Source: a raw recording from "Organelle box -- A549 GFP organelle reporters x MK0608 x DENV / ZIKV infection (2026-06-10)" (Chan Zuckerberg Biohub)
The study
Live human A549 lung adenocarcinoma cells, each well carrying one GFP organelle marker and one mCherry virus reporter, were imaged every 6 h with or without dengue or Zika virus, and with the antiviral MK-0608 (blocks viral genome replication) or DMSO.

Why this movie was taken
It is one of 9 fields of an uninfected well (06) with 30 µM MK-0608, a control for drug without virus. Companion conditions are uninfected with DMSO, and dengue with DMSO or MK-0608. Top left: GFP-G3BP1, a stress granule marker, maximum projection that may not span the whole cell depth. Top right: label-free phase, one plane. Bottom left: mCherry pAL40, a dengue infection sensor; from general knowledge, such sensors are anchored in the endoplasmic reticulum and enter the nucleus when cut by viral protease. Bottom right: merge, GFP green, mCherry magenta. Spinning-disk confocal, 0.352 µm per pixel. Four frames, at 0, 6, 12 and 18 h after the first; the time of drug addition is not given. Fluorescence is reduced in size, gamma 0.7, fixed contrast, and may saturate; bleaching, drift and focus are uncorrected. Cells can move, divide or detach unseen between frames.

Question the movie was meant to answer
Without virus but with MK-0608, how do G3BP1, the sensor and the cells look over 18 h, and does anything change?

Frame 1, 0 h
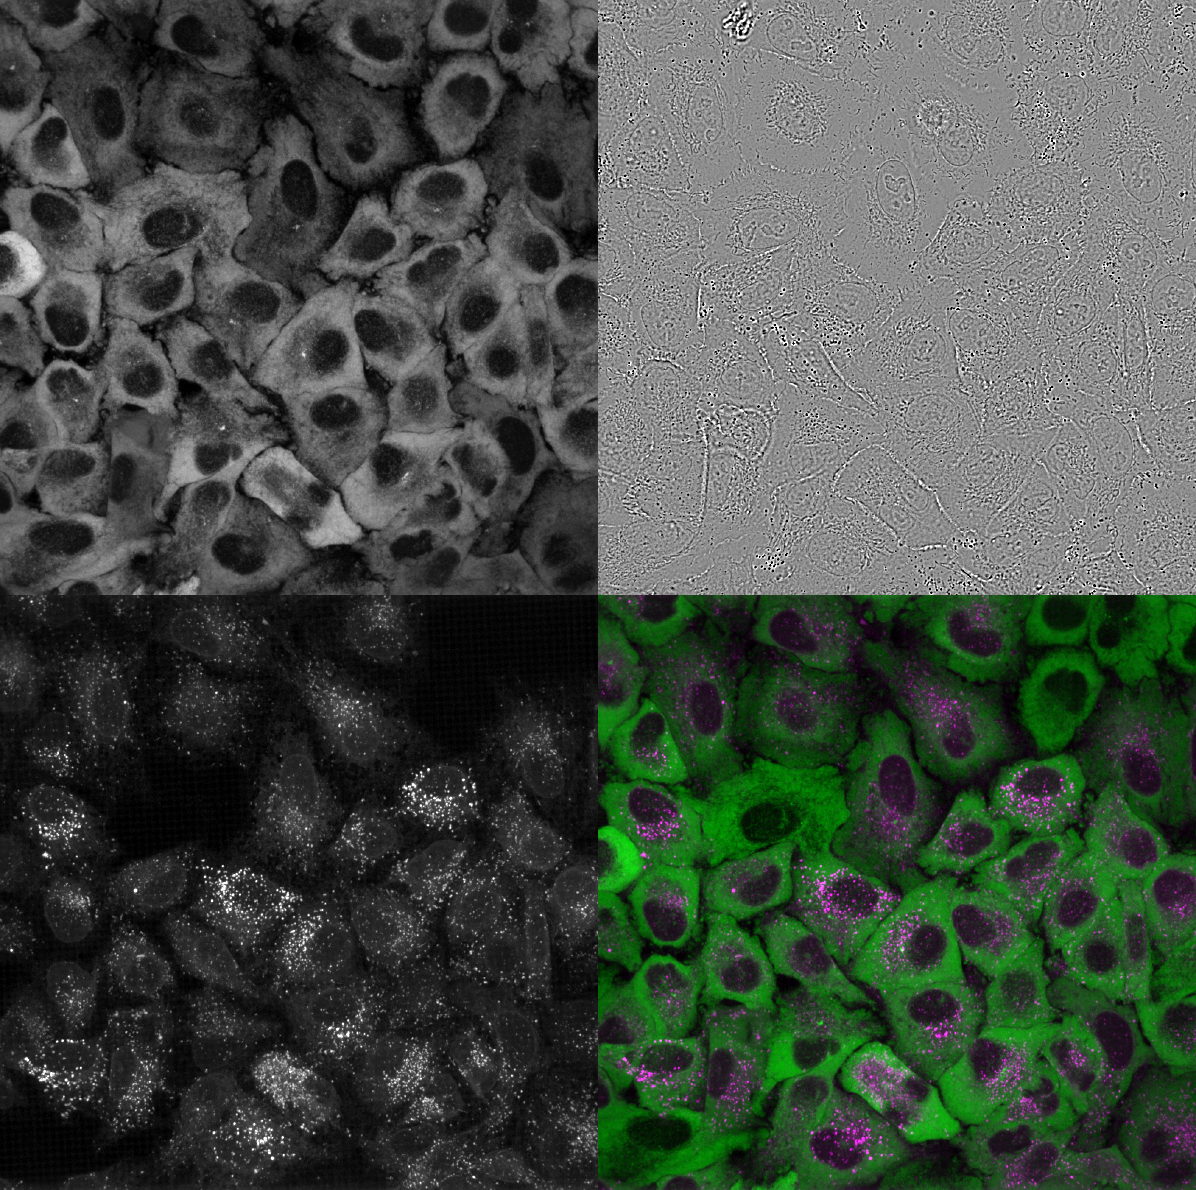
These A549 cells form a nearly confluent, still dividing epithelial sheet carrying two reporters. G3BP1 is an RNA-binding protein that normally stays dissolved in the cytoplasm; when stress stalls translation, mRNAs released from polysomes let it condense into stress granules (PMC10824102). The pAL40 sensor should stay tethered to the ER until dengue protease cuts it and its mCherry enters the nucleus. With no virus here, MK-0608, a nucleoside analogue aimed at the viral polymerase, has no viral target, so the well tests whether the drug alone stresses cells or disturbs either reporter.

At this first time point the cells look largely unstressed. G3BP1 fills the cytoplasm smoothly and is depleted from nuclei. Nearly half the cells hold one or a few small foci, typically in a single spot beside the nucleus where sensor puncta also gather, unlike the scattered granules of an acute stress response; these may mark the centrosome region, though nothing here identifies it. Most cells are spread, but one rounded, refractile cell has lost its nucleus and shows a single bar that excludes G3BP1, probably a metaphase plate. Some nuclei are already kidney-shaped, bilobed or paired.

The sensor is uncut by its main criterion: nuclei are dim, some with a thin rim expected of ER-tethered protein in the nuclear envelope, while mCherry sits in a faint cytoplasmic haze and bright perinuclear puncta. These puncta are probably lysosomes, where mCherry keeps fluorescing (PMC3931630), though sensor aggregates are possible. Some G3BP1-positive cells show almost no sensor, so they could not report cleavage.

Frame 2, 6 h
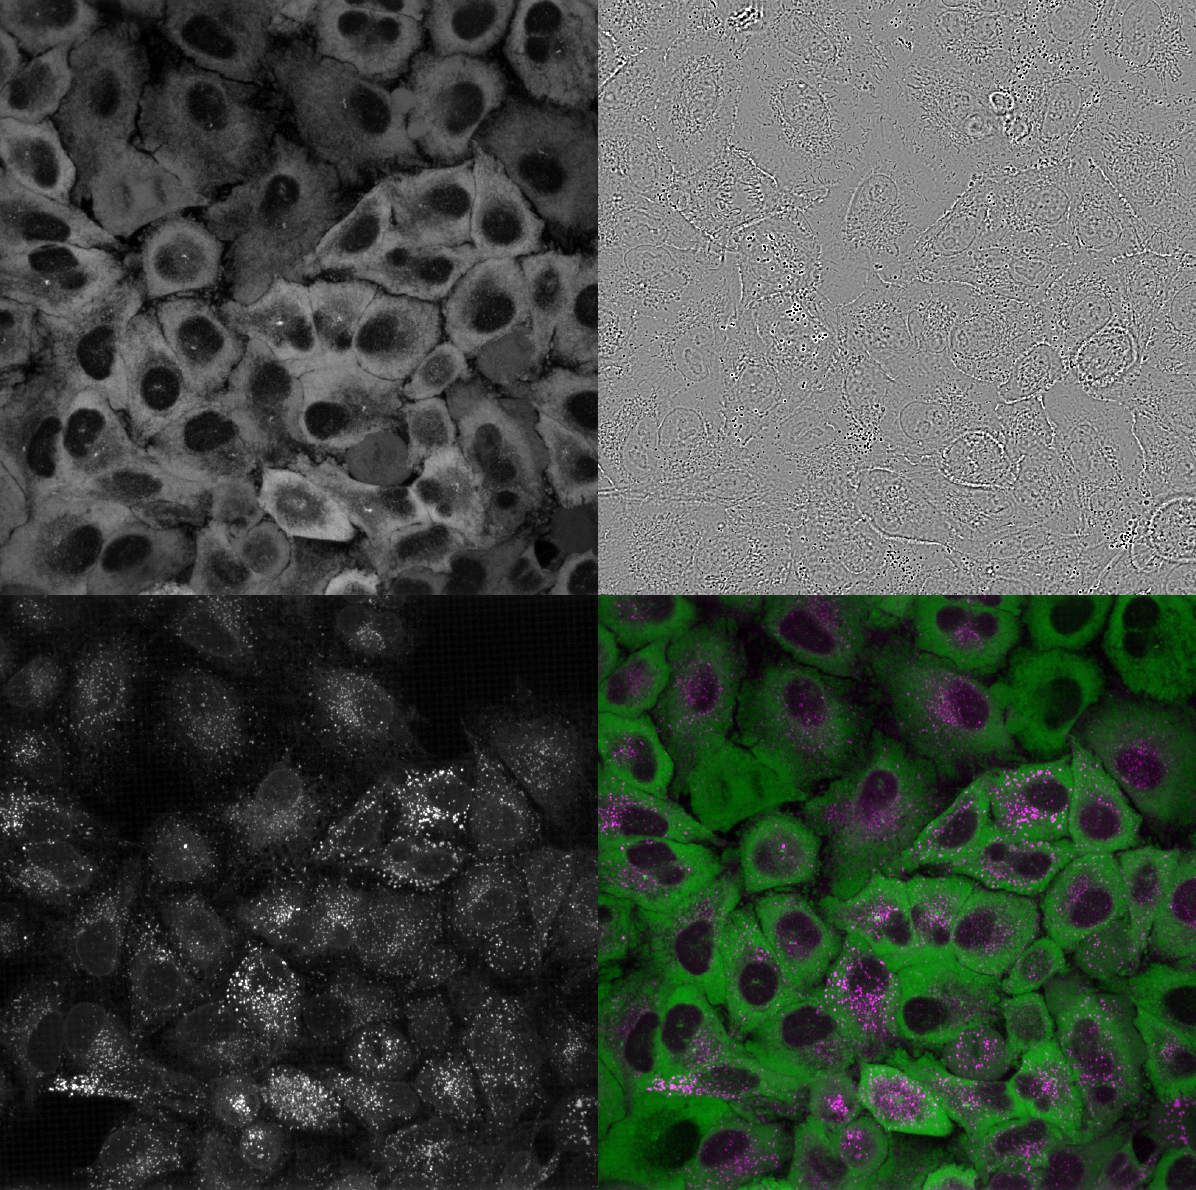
The sheet is still cycling and rearranging, with no sign that MK-0608 has halted division or triggered a stress response. One flat, almost sensor-free cell has lost its dark nucleus and shows two parallel bars about 12 µm apart that exclude G3BP1, most likely chromosome sets separating in anaphase. Three rounded, refractile cells with even G3BP1 are probably also mitotic: once the nuclear envelope breaks down, cytoplasmic G3BP1 can mix through the cell, and in one of them both reporters leave a small central gap, as condensed chromosomes would. With one probable metaphase cell at 0 h, division is continuing rather than starting. Nuclei have risen from about 58 to about 70, although arrivals from outside the field could contribute, and neighbours have shifted enough that many cells cannot be matched with certainty. Two small phase-bright spheres filled with G3BP1 and lacking a nucleus, each about 8 µm across, are probably blebs or fragments of a dying cell, but they are isolated.

G3BP1 stays diffuse in interphase cells, with the same kind of juxtanuclear foci as before, so translation is probably not broadly stalled. Its roughly 10% lower overall brightness could be bleaching, focus or lower expression; fields without drug in this experiment also dim. The sensor remains in cytoplasmic puncta with no clear shift into nuclei, as expected without viral protease.

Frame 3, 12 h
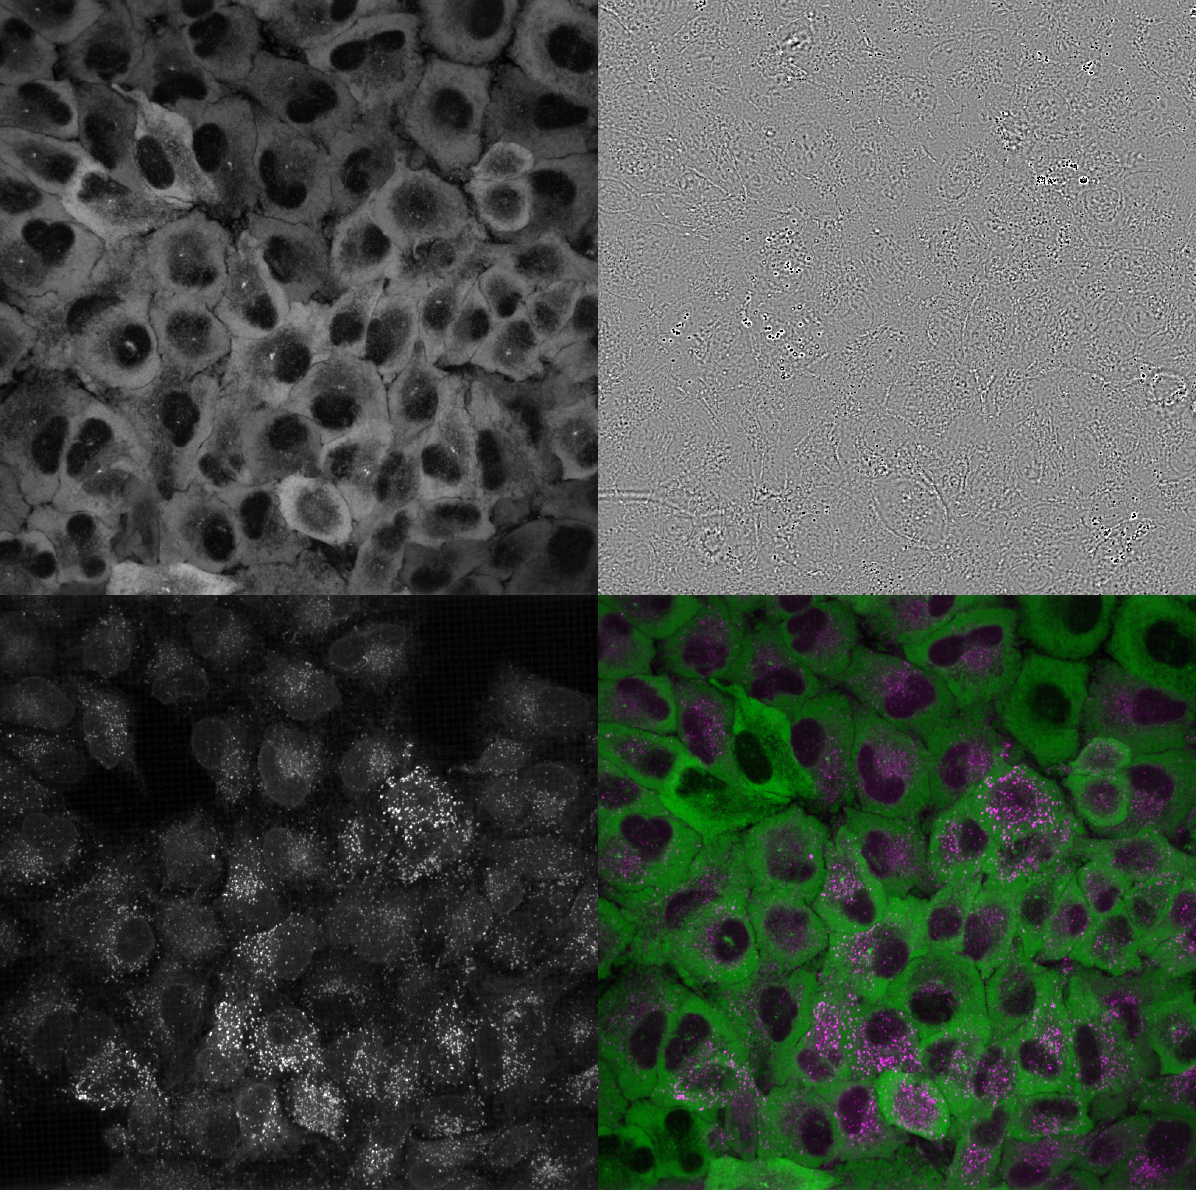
The sheet is filling in, most likely by division and spreading, so MK-0608 has not visibly stopped growth. The darkest gaps between cells have shrunk, and counted nuclei have risen from about 70 to nearly 80, including a cluster of small cells and a tight pair of small, G3BP1-rich cells that are probably recent daughters, although migration could also contribute. The rounded cells with even G3BP1 seen at 6 h are gone; most have probably finished mitosis and flattened, but none can be traced through it, and detachment is possible.

G3BP1 remains diffuse and cytoplasmic, with the same kind of juxtanuclear focus in many cells, so there is still no sign of widespread stress granule assembly. Several nuclei are notched or crescent-shaped, and the hollow often faces the G3BP1-poor area where sensor puncta and the focus gather, so crowded organelles may press into the nucleus or lie over it. One nucleus encloses a bright G3BP1 patch with faint sensor signal at the same place, probably cytoplasm and ER membrane caught in a nuclear fold.

The sensor stays in perinuclear puncta. Some nuclei show, as at 0 h, a faint haze with a brighter rim, consistent with intact sensor in the nuclear envelope, which is continuous with the ER; a little free mCherry cannot be excluded. The nuclear level has not risen, so no cleavage is being reported.

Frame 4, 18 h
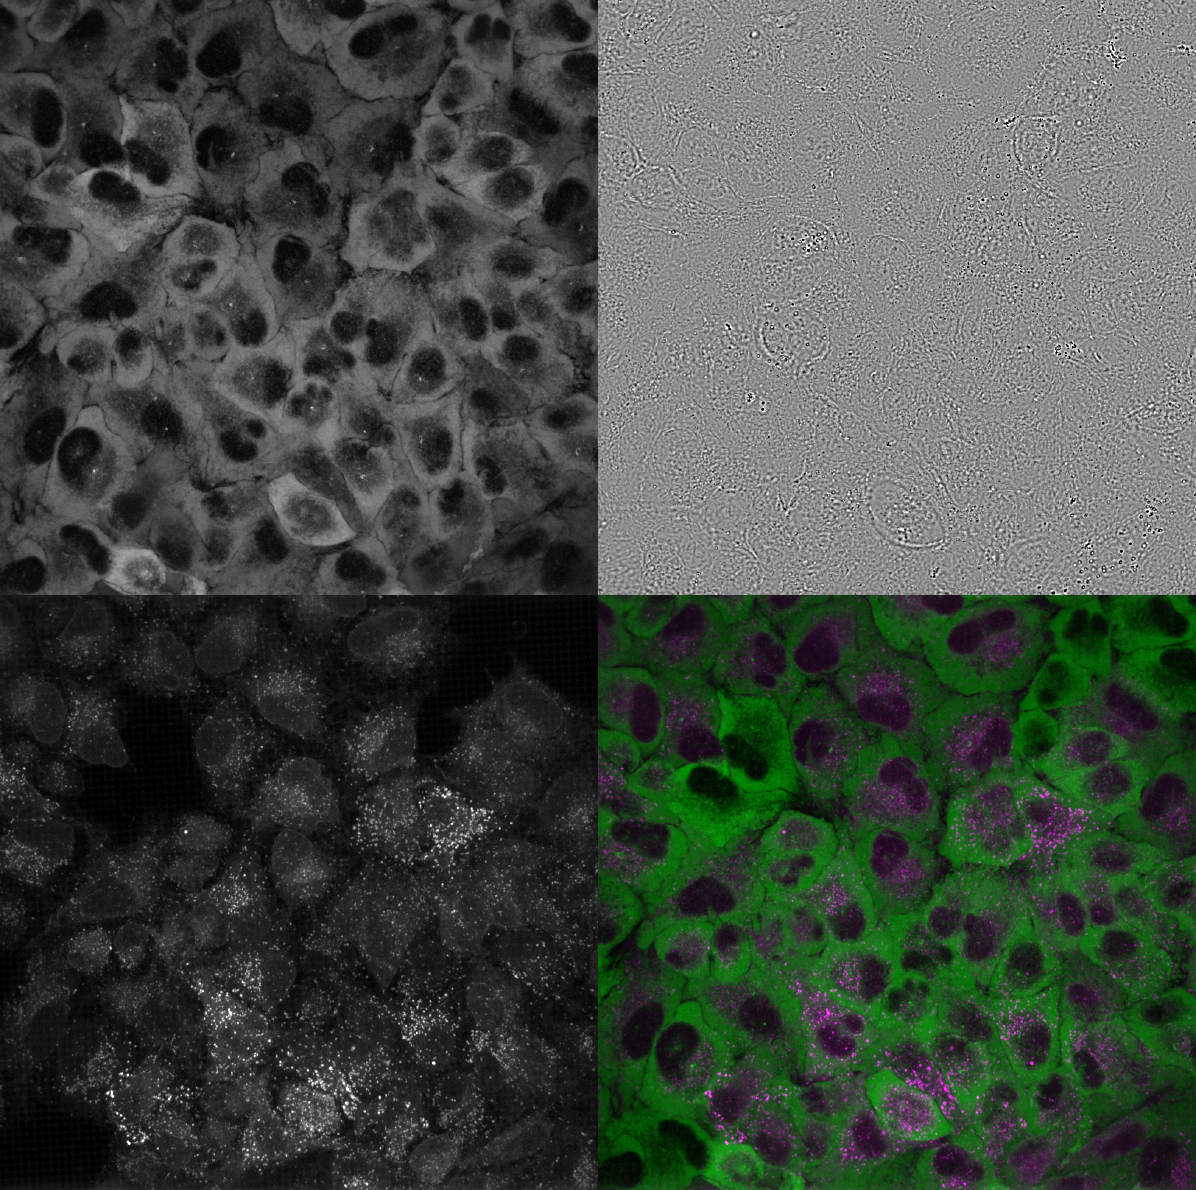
The sheet stays alive and crowded, and neither reporter shows a drug-induced response by 18 h. Cells press together and partly overlap, and counted nuclei stand at just over 80, only slightly above 12 h. Some nuclei carry a G3BP1 haze; in one the sensor-marked nuclear envelope extends well beyond the G3BP1-free area, which shows that G3BP1 darkness does not always trace the whole nucleus, probably because cytoplasm lies above or below it in the projection. Several nuclei are lobed or crossed by curved G3BP1-positive creases, which supports the earlier nuclear-fold reading. One small central cell has a cluster of nuclear lobes, perhaps after a recent or faulty mitosis. Indented and paired nuclei were present from 0 h, and uninfected DMSO fields of this experiment also contain many lobed nuclei from their first frame, so they are not evidence of a drug effect. Several pairs of small neighbouring cells look like recent daughters. No clear anaphase is visible, but 6 h sampling misses most divisions.

G3BP1 remains diffuse, with about as many small juxtanuclear foci as at 0 h despite more cells, arguing against sustained, widespread stress granule assembly. The sensor still sits in perinuclear puncta and faint nuclear rims, without bright nuclear filling, as expected if it is uncut. Brief stress granule episodes, or a response before the first frame, could have been missed.

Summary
G3BP1 normally stays dissolved in the cytoplasm and condenses into granules with mRNA when translation stalls. The sensor should stay ER-tethered until viral protease releases its mCherry. At 0 h, A549 cells formed a nearly confluent sheet with smooth cytoplasmic G3BP1, small juxtanuclear foci in nearly half the cells, sensor in perinuclear puncta, probably lysosomes, and one probable metaphase cell. At 6 h, one cell was probably in anaphase, and three rounded cells with even G3BP1 were probably mitotic. By 12 h these rounded cells were gone, gaps had narrowed, and small cells crowded part of the field, consistent with division, spreading and perhaps immigration. At 18 h the sheet was crowded and partly overlapping. Counted nuclei rose from about 58 to 70, 78 and 82, approximate because lobes and overlap blur the count. G3BP1 became about 12% dimmer over 18 h, which bleaching, focus or lower expression could explain; two uninfected DMSO fields dimmed at least as much. At no sampled time did stress granules spread through the sheet or mCherry brightly fill the nuclei. The system behaved like growing epithelium without a detectable virus or acute stress response.

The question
Largely answered for large effects. Under MK-0608 without virus, G3BP1 stays diffuse with a steady number of juxtanuclear foci (about 40 to 50 detected spots per frame), and the sensor stays in puncta and faint nuclear rims in all four frames. Two uninfected DMSO fields give similar spot numbers (about 25 to 50), so the foci do not need the drug. The reporters can respond in this experiment: in a dengue field with DMSO, mCherry filled many nuclei from 6 h and most by 12 h, and some cells held many bright G3BP1 granules at 18 h. The main change here is in the cells: probable mitoses at 0 and 6 h, then crowding at 12 and 18 h, without visible mass death. Limits remain: there is no known pre-drug frame, faint nuclear haze limits detection of weak cleavage, sensor-poor cells cannot report, 6 h gaps would miss brief granules, and a few fields cannot compare growth rates or rare toxicity.

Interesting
1. Lobed, creased or paired nuclei occur in every frame, including 0 h, and uninfected DMSO fields also contain many, so a drug cause is not supported. In several cells the hollow faces the area where sensor puncta and the G3BP1 focus gather. Crowded organelles may indent the nucleus or simply overlie it, and some paired nuclei may follow failed cytokinesis. I am confident that such profiles occur, less so of the true nuclear outline, because in some cells the sensor-marked envelope is smoother or larger than the G3BP1-free area. DNA, lamin and centrosome labels in z-stacks, imaged every 5 to 10 min, would separate these.

2. A G3BP1-bright, sensor-rich cell sits in nearly the same place in every frame. At 0 h, phase shows two oval nuclei beside its broad G3BP1-poor gap, and the gap itself is packed with sensor puncta, so it is probably an organelle-filled region rather than chromosomes. The cell may be binucleate, although an overlapping neighbour is possible; in later frames puncta and haze hide the nuclei. Identity is moderately likely. Frequent tracking and z-stacks would test this.

3. Sensor-poor cells adjoin one another in patches throughout, suggesting inherited reporter silencing or a mixed starting population. The patches are clear; clonality is a guess. Lineage tracking, or sorting and regrowing these cells and measuring reporter DNA and mRNA, would test it.

